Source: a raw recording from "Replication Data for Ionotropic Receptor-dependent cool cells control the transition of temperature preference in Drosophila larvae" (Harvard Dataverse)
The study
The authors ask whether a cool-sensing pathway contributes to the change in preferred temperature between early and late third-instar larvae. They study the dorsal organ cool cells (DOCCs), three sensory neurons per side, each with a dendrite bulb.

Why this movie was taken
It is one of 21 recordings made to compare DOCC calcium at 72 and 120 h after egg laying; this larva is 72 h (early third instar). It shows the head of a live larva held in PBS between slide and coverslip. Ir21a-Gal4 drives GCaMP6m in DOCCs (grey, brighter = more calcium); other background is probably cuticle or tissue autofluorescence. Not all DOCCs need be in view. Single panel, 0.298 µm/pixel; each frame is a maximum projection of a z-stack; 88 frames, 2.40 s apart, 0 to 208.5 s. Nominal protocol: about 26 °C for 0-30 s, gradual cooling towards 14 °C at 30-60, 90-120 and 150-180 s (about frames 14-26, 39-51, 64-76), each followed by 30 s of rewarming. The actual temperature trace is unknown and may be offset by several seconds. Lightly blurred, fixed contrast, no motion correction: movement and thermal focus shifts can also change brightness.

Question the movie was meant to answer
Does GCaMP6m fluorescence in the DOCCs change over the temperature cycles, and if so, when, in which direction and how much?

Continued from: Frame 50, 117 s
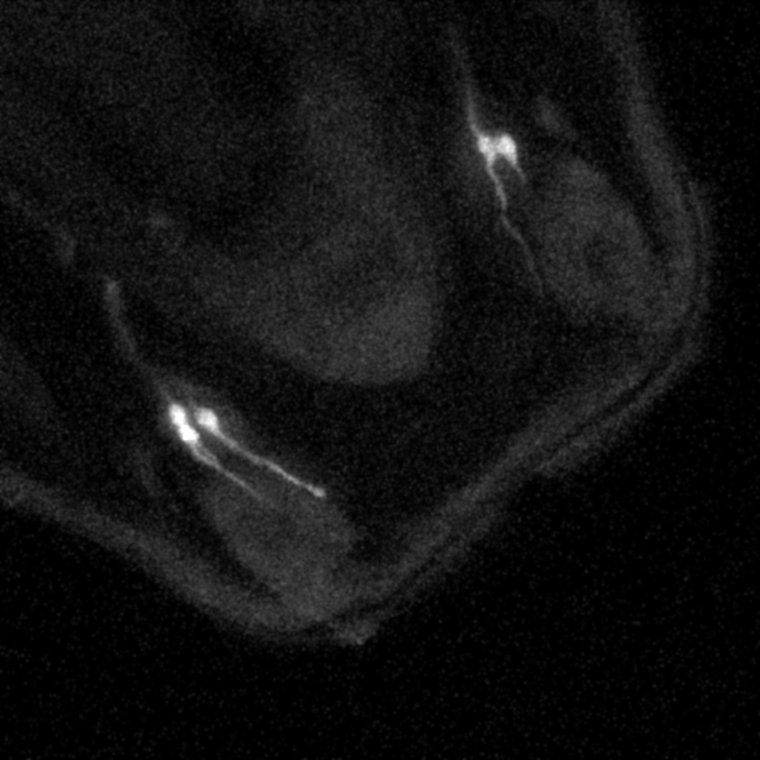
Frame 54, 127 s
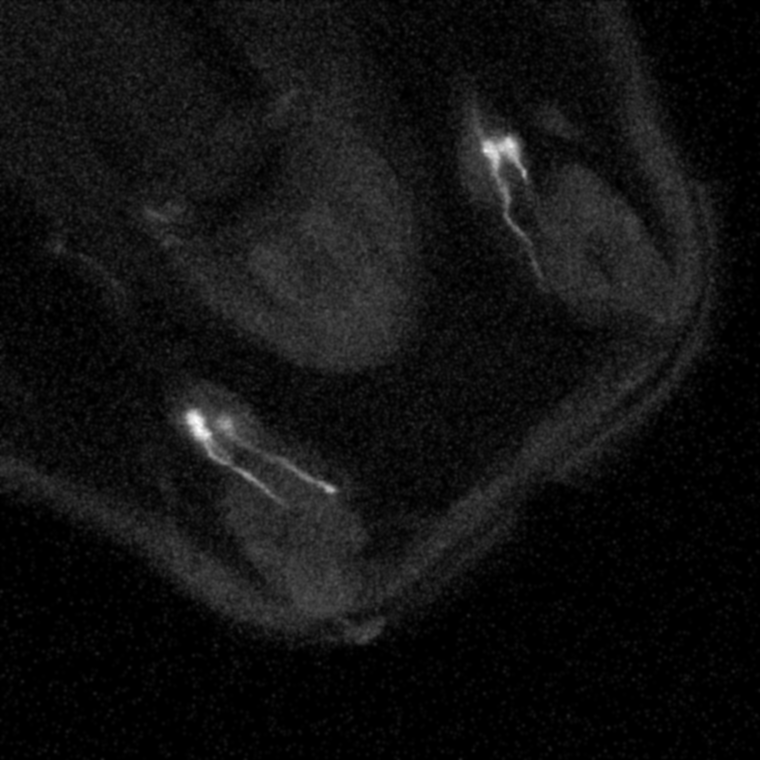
The DOCCs carry their high calcium past the nominal end of the second cooling, with no coordinated switch-off yet, while the head repeats the deformation seen near 60 s. The central tissue retracts and shows a different internal outline by 125 s, the axon behind the three-cell cluster drops out, and forward dendrites sharpen on both sides.

In that cluster, the third soma is brightest at 120-125 s and then dims by 127 s. The inner soma fades steadily from 122 s to less than half its plateau by 127 s, although its dendrite and probable bulb remain visible. The same soma faded at this phase before and came back only slightly above its warm level, so both loss from the imaged depth and an early fall in its calcium probably contribute. The movement appears locked to the temperature cycle, through thermal shift of the mount or a cold-evoked contraction.

Across the head, the paired somata weaken slightly as their dendrites brighten, again mainly suggesting depth. Early calcium decline could be hidden beneath this, as rewarming reaches the cells with some lag.

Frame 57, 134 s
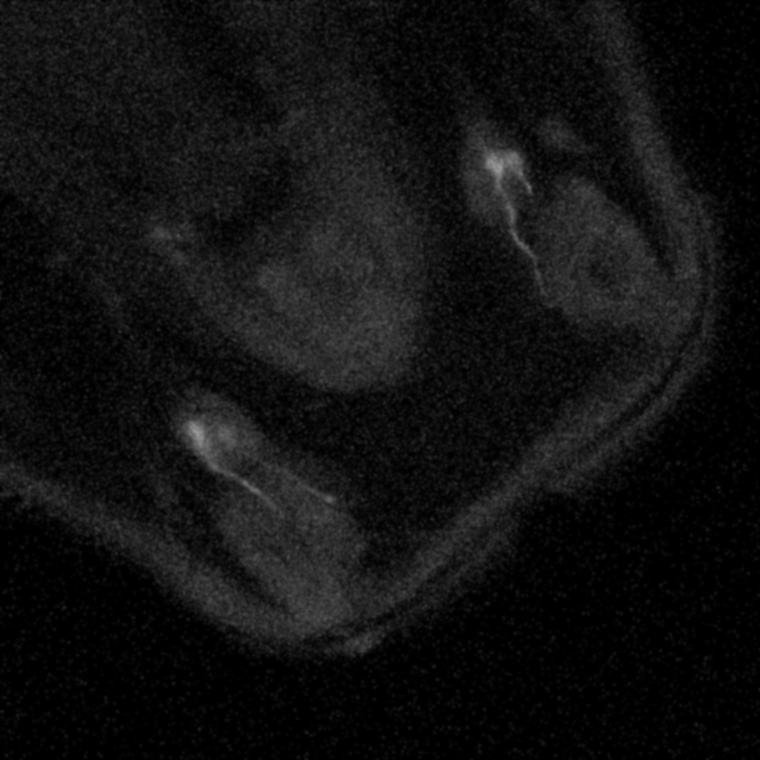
The DOCCs on both sides now switch off for the second time, so the calcium fall on rewarming repeats along with the rise on cooling. GCaMP6m dims at each step from 129 s, and by 134 s the paired somata and the outer soma across the head are well below their plateau, though still above their warm level. Dendrites fade with the cell bodies, and the inner cell's probable bulb shrinks to a faint point.

The head tissue shifts back toward the head tip, as at 65-70 s, and some blurring contributes. Yet nearby tissue does not dim to match, and no DOCC structure sharpens in exchange, so falling calcium is the better reading. The inner soma does not recover as the head moves back, so its fade from 122 s, several seconds ahead of its neighbours, probably included real calcium decline.

The coordinated fall starts about 9 s after nominal cooling ends, against roughly 12 s in the first cycle. Thermal lag and slow clearance could explain both delays.

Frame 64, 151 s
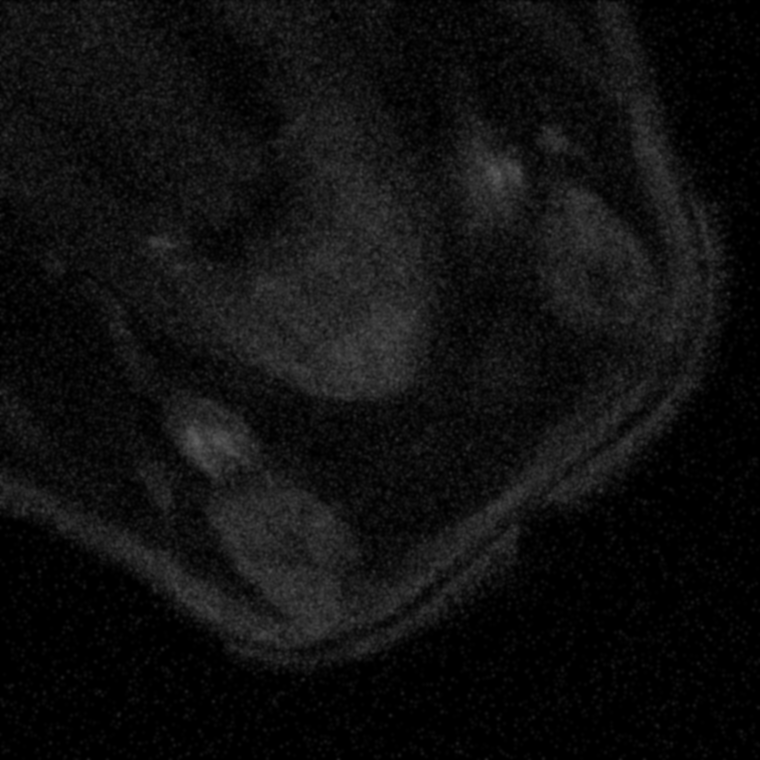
The DOCCs finish their second switch-off. GCaMP6m falls fastest up to about 139-144 s, then changes little to 151 s. Dendrites on both sides disappear into the tissue by about 146 s, leaving soft somata modestly brighter than the ganglion around them. This is the expected tail as rewarming removes the cool-evoked drive and calcium is pumped out, smoothed by reporter decay.

The somata again end below their level at the start of the recording. While surrounding tissue is still close to its starting brightness, at 137-146 s, they stand roughly a fifth less above the ganglion; they look dimmer still by 151 s, but the sensory-organ tissue fades then too, so focus adds to that. Suppression by warming and bleaching both remain possible.

In the three-cell cluster, the outer soma falls to nearly match the inner one, although at the start it was the brighter of the two. With depth changing, this does not separate reporter abundance from a real difference in response.

The third cooling is nominally just beginning and no rise has started, which is compatible with the several-second lag of the second cycle.

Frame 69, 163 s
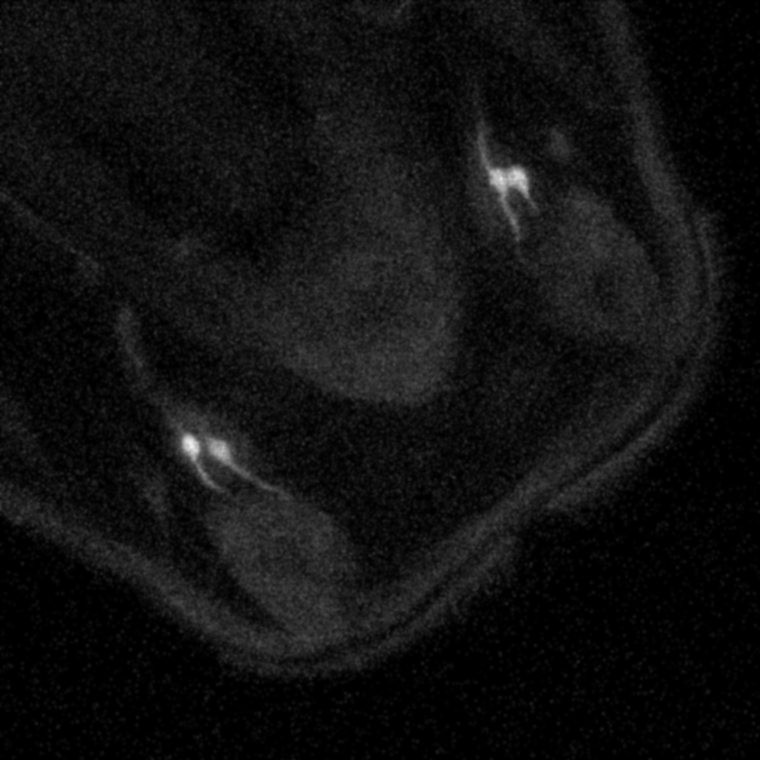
The DOCCs on both sides fire up for a third time, so calcium has now risen in every nominal cooling. GCaMP6m stays low to 156 s. The inner soma of the three-cell cluster and its dendrite brighten slightly at 158 s, then both clusters rise steeply from 161 to 163 s, along with dendrites and backward-running axons. The central tissue moves toward the head tip beforehand, so sharper focus may help reveal the processes, but it does not brighten, making renewed cool-driven depolarisation the better explanation.

Here the inner soma leads, as it did narrowly at 96 s, and the outer overtakes it only at 163 s, nearly tripling in one frame. In the first cycle the outer led instead, so the order of onset is not fixed; what recurs is the shape, a gradual climb in the inner cell and an abrupt one in the outer. Two DOCC types with different kinetics would fit that.

Onset lags nominal cooling by about 8-11 s, against 1 s and 6-8 s before. A drifting thermal cycle or a threshold shift after repeated cooling could explain that; without the temperature trace I cannot choose.

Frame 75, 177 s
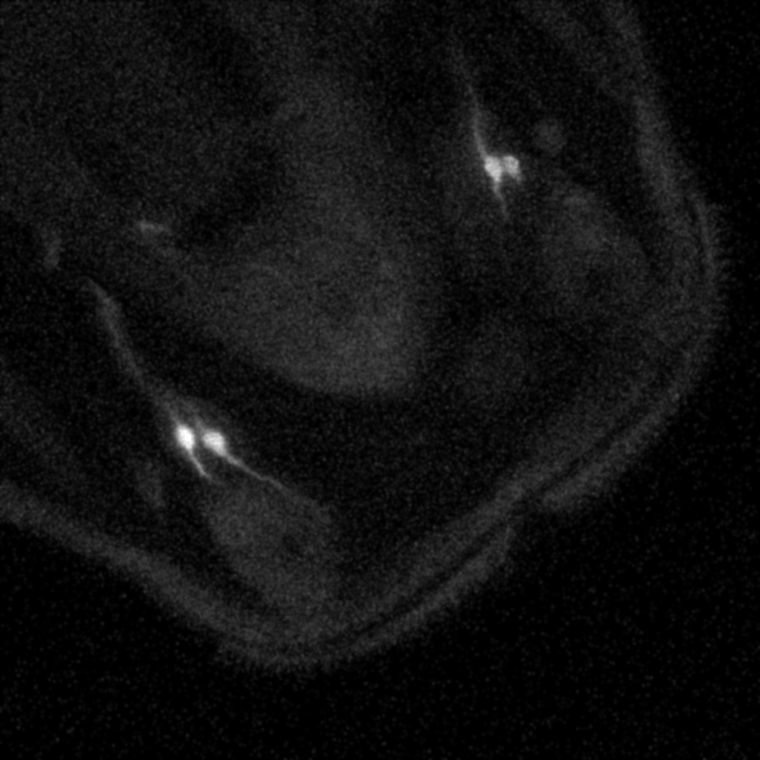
The DOCCs complete their third calcium rise and hold it, so the response is again a steep onset followed by sustained activity. GCaMP6m gains little after about 165-168 s in the brightest somata. Continued cooling probably keeps entry and removal in balance. Few somata now reach the contrast ceiling: the paired cluster plateaus about a quarter below its first-cycle level, which was itself partly clipped. Adaptation would fit, but the warm level has dropped by a similar share, so bleaching or depth could explain much of it.

In the three-cell cluster, the inner soma brightens more slowly and approaches the outer by 173-177 s, some 12 s after onset, close to its lag in both earlier cycles. The order at onset varies, but this slower approach to plateau repeats, suggesting a difference in drive or calcium handling. The third soma is still not resolved.

The head shifts backward from about 170 s. The axon behind this cluster becomes traceable further and a short process appears behind the inner soma, probably its axon. Across the head, the paired somata weaken slightly and one dendrite is lost by 175 s, but neighbouring tissue fades too, favouring a depth change over early switch-off.

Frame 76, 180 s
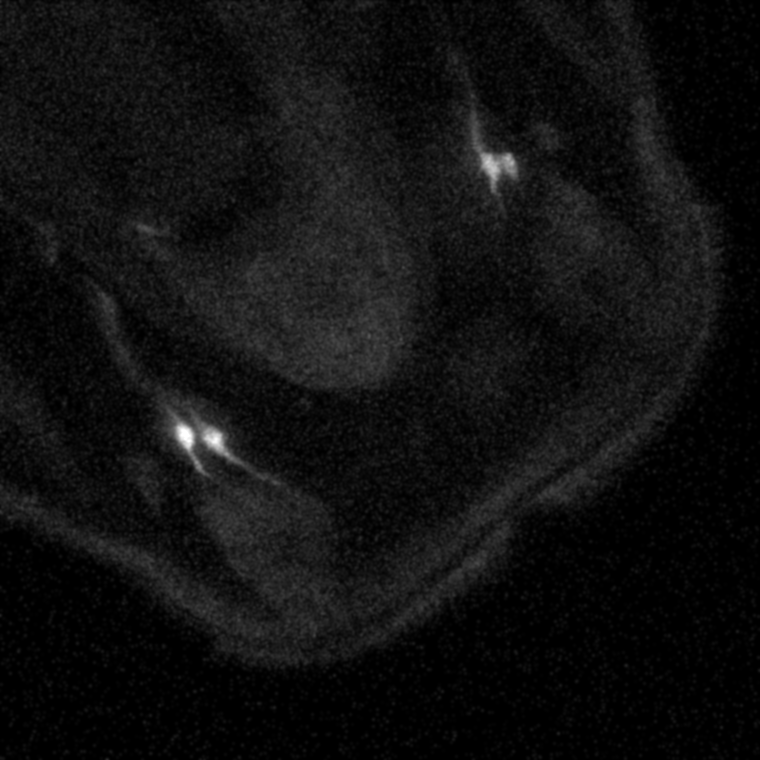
The DOCCs stay strongly active as the third nominal cooling ends, with no switch-off on either side. In the three-cell cluster, both visible somata and their dendrites keep essentially the same GCaMP6m signal, so calcium entry probably still balances removal. That fits the earlier cycles, in which activity outlasted the nominal cooling by roughly 9-12 s.

What changes is the head: the central tissue pulls backward and its outline is reshaped within one frame, while the neurons move much less. This is the deformation seen near 60 and 125 s, so it again accompanies late cooling, through a cold-evoked contraction or thermal movement of the mount. The paired somata across the head shift with it and look slightly softer, more likely from depth than falling calcium.

The third soma is still not resolved about 19 s after onset, within the 17-22 s at which it appeared before, so its absence does not yet decide between late recruitment and depth.

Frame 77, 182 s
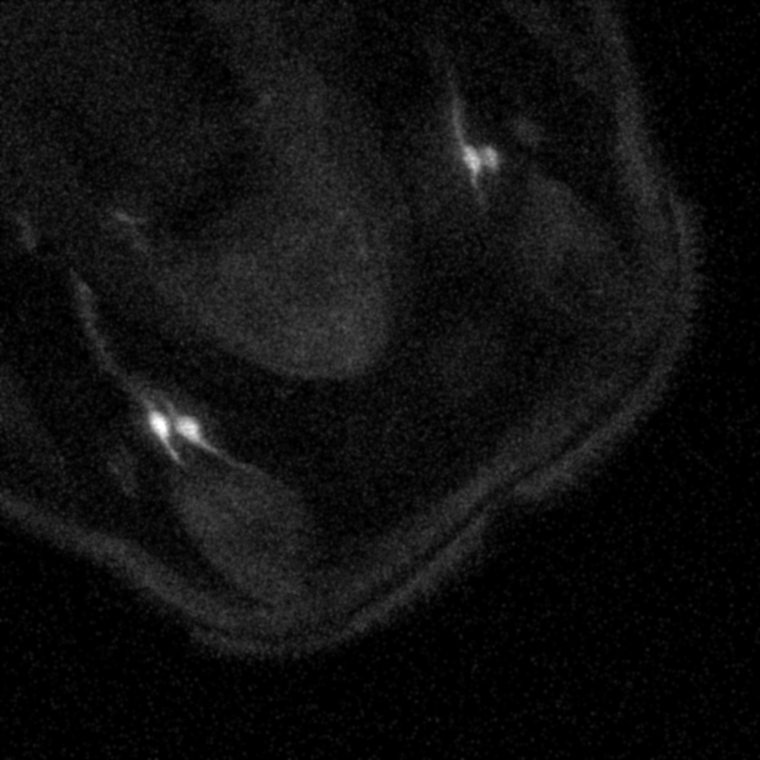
The DOCCs on both sides remain strongly active just past the nominal end of the third cooling, with no sign of switching off. In the three-cell cluster, the inner and outer somata hold their GCaMP6m signal near the contrast ceiling, and the paired somata across the head stay about as bright. Calcium entry therefore probably still balances removal, as expected if rewarming reaches the cells late.

The main change is mechanical. Cuticle, central tissue and both neuron clusters move backward together by about the spacing between the two somata, with little change in their arrangement. Unlike the deformation at 180 s, this looks like a whole-head displacement: the larva probably slid or pulled back, or the mount shifted. The inner dendrite is followed slightly less far forward, most likely from a small depth change.

About 21 s after onset the third soma is still unresolved, which slightly weakens recruitment at a fixed delay, though it may lie outside the imaged depth.

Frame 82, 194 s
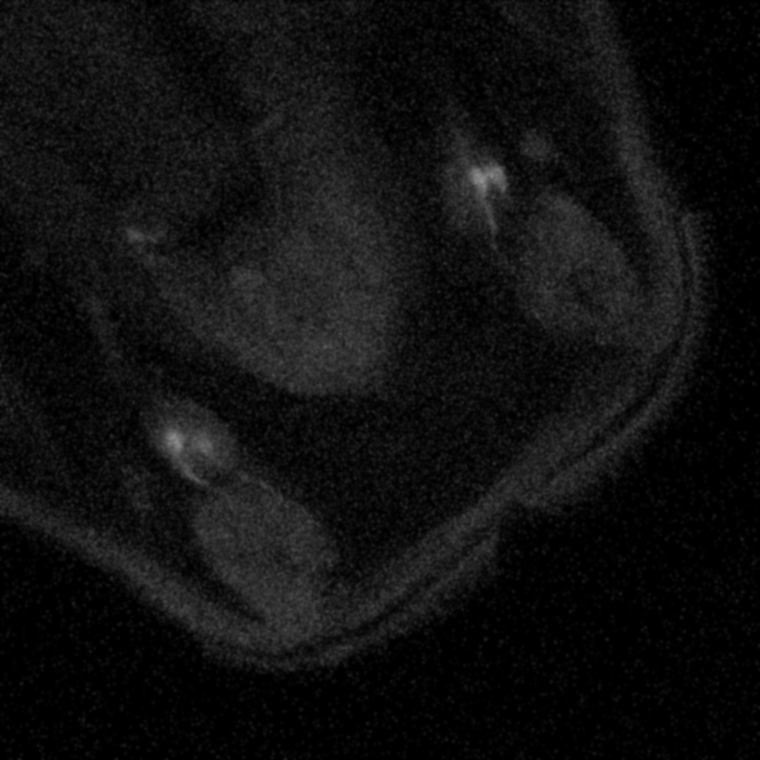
The DOCCs on both sides switch off for the third time, so each calcium rise has now been followed by a fall around rewarming. In the three-cell cluster, the inner soma dims from about 185 s, while the outer one holds until about 187 s and falls clearly from 189 to 194 s. The paired somata across the head weaken mainly over those last frames. Rewarming has probably withdrawn the depolarising drive, leaving calcium to be cleared.

The axons fade first and a faint oval, probably the ganglion, appears around the somata, so depth is changing too. But central and neighbouring tissue does not dim, and both somata stay in view, which favours real decline. The inner cell's early fade, seen near 60 and 127 s, was therefore probably partly calcium loss. Slow to reach plateau, first to fall and nearer the head tip, it resembles the B-type DOCC of other work, which responds more slowly and only at lower temperature than A-type cells (PMC11459462), although its early stirring in the last two cycles does not fit a simple higher threshold.

The third soma never appeared within 33 s of onset, which further weakens fixed-delay recruitment and favours depth.

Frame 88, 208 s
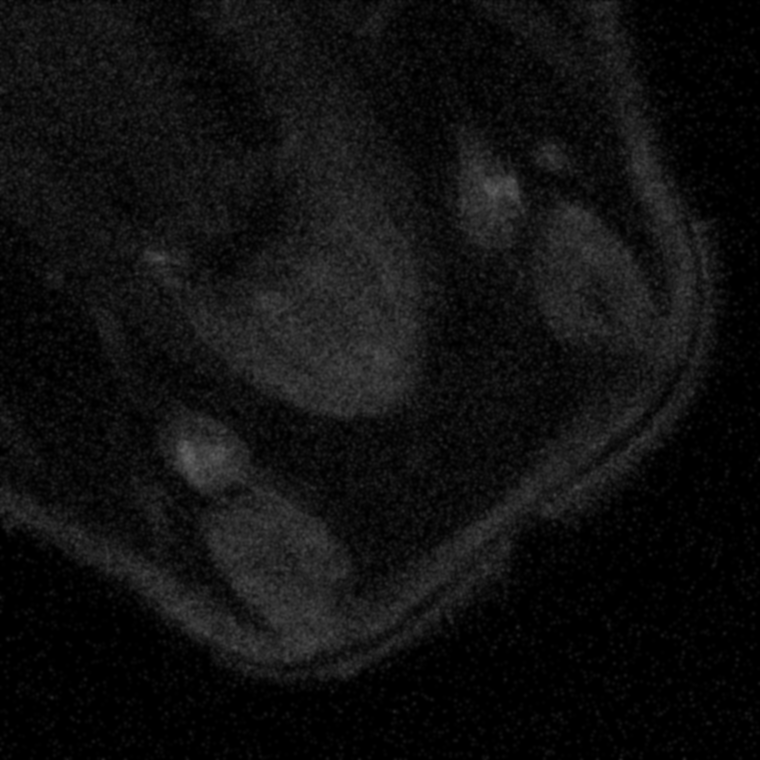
The DOCCs on both sides finish their third switch-off. GCaMP6m falls mainly up to about 201-204 s, then changes little to 208 s. Dendrites fade over the same steps, and the inner and outer somata of the three-cell cluster converge into a soft glow within the probable ganglion. Head tissue slides toward the head tip, so some blurring contributes, but that tissue keeps its brightness. Clearance of calcium after rewarming therefore remains the better reading. The somata end about 30% less above the ganglion than at the start, as after the earlier cycles; the steady first 26 s argues against constant bleaching alone, but light exposure, blurring and suppression by warming cannot be separated here.

Across the recording, calcium rises bilaterally with each nominal cooling, reaches at least several-fold above surrounding tissue, and reverses around rewarming. The contrast ceiling hides true peak sizes in the first cycle. Onsets came progressively later, yet the declines did not, so a simply delayed temperature cycle, which I offered earlier, does not explain both. The active period at half height shortened from about 41 to 33 to 29 s, perhaps through adaptation, a raised threshold or altered thermal ramps; the real temperature trace would be needed to choose.

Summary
Dorsal organ cool cells (DOCCs) report cooling to the larval brain. In other work, their cooling response needs Ir21a, Ir25a and Ir93a, and each side has two A-type cells and one slower B-type (PMC11459462). Cooling depolarises the cells, probably admitting calcium through voltage-gated channels, and warming withdraws that drive. Here, DOCCs on both sides held a steady level until 29 s, then GCaMP6m rose steeply from 31 s and held high through 60 s. It fell from about 72 s and was below its starting level by 84-93 s. A second rise began at 96-98 s, was sustained at 113 s, and reversed from about 129 s. A third began at 158-163 s and fell between 185 and 204 s, leaving soft, dim somata at 208 s. Dendrites and axons brightened and faded with the somata. Entry probably balanced removal at plateau, while the slow falls combine calcium clearance and reporter decay. The head also shifted, so some somata probably moved in and out of the imaged depth; near 60-65 s a third soma on one side was left bright while its two neighbours vanished.

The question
Yes: GCaMP6m rises bilaterally around each nominal cooling and falls around each rewarming. Rises appear at frames 13-16, 40-43 and 66-70, and falls at about frames 31-36, 54-61 and 77-85. Surrounding tissue does not follow, so focus alone cannot explain them. Three other 72 h recordings of the dataset show the same three cycles. In the first cycle somata reach at least three to four times their starting fluorescence, a lower bound because many are clipped and background is included. Direction and repetition are answered clearly, size only partly: clipping, movement and the processed contrast prevent a reliable ΔF/F. The unclipped paired somata plateau about a quarter lower in the third cycle than in the first. Without the temperature trace, no threshold can be given. One 72 h larva says nothing about change by 120 h.

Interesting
DOCC onsets slip later, about 1, 6-8 and 8-11 s after nominal cooling, while declines do not, so the active period at half height shortens from about 41 to 33 to 29 s. Two of three other 72 h recordings show a similar slip, so it is not peculiar to this larva. Adaptation, a raised threshold or altered ramps could cause it. The timing is fairly clear, the cause uncertain. Logging temperature at the head during identical repeated ramps would test it.

After each cycle the somata end about 20-30% less above the ganglion than at the start, though tissue is nearly as bright as before, and signal also drops below its start in the three other recordings. Warming may suppress calcium below a level that was not true rest at 26 °C, or the reporter may bleach. A no-cooling control under equal illumination would separate these.

On the side where two somata separate, the inner one climbs gradually and takes roughly 5-12 s longer to approach plateau in every cycle, and it dims before the outer one, most clearly in the second and third. It lies nearer the head tip, so it may be the B-type DOCC, although it stirs first in the second and third cycles, which a simple higher threshold would not predict. Confidence is moderate, because depth and clipping interfere. Single-cell labelling with a calcium-insensitive reference marker, plus graded temperature steps, would help.

Central head tissue retracts around each end of cooling, furthest at about 65, 125 and 182-185 s, a few seconds after the nominal turn to rewarming. This may be a cold-evoked contraction or thermal movement of the mount. Recurrence is convincing, its origin unknown. Imaging beads and dead larvae, then silencing DOCCs or motor neurons, could separate these.

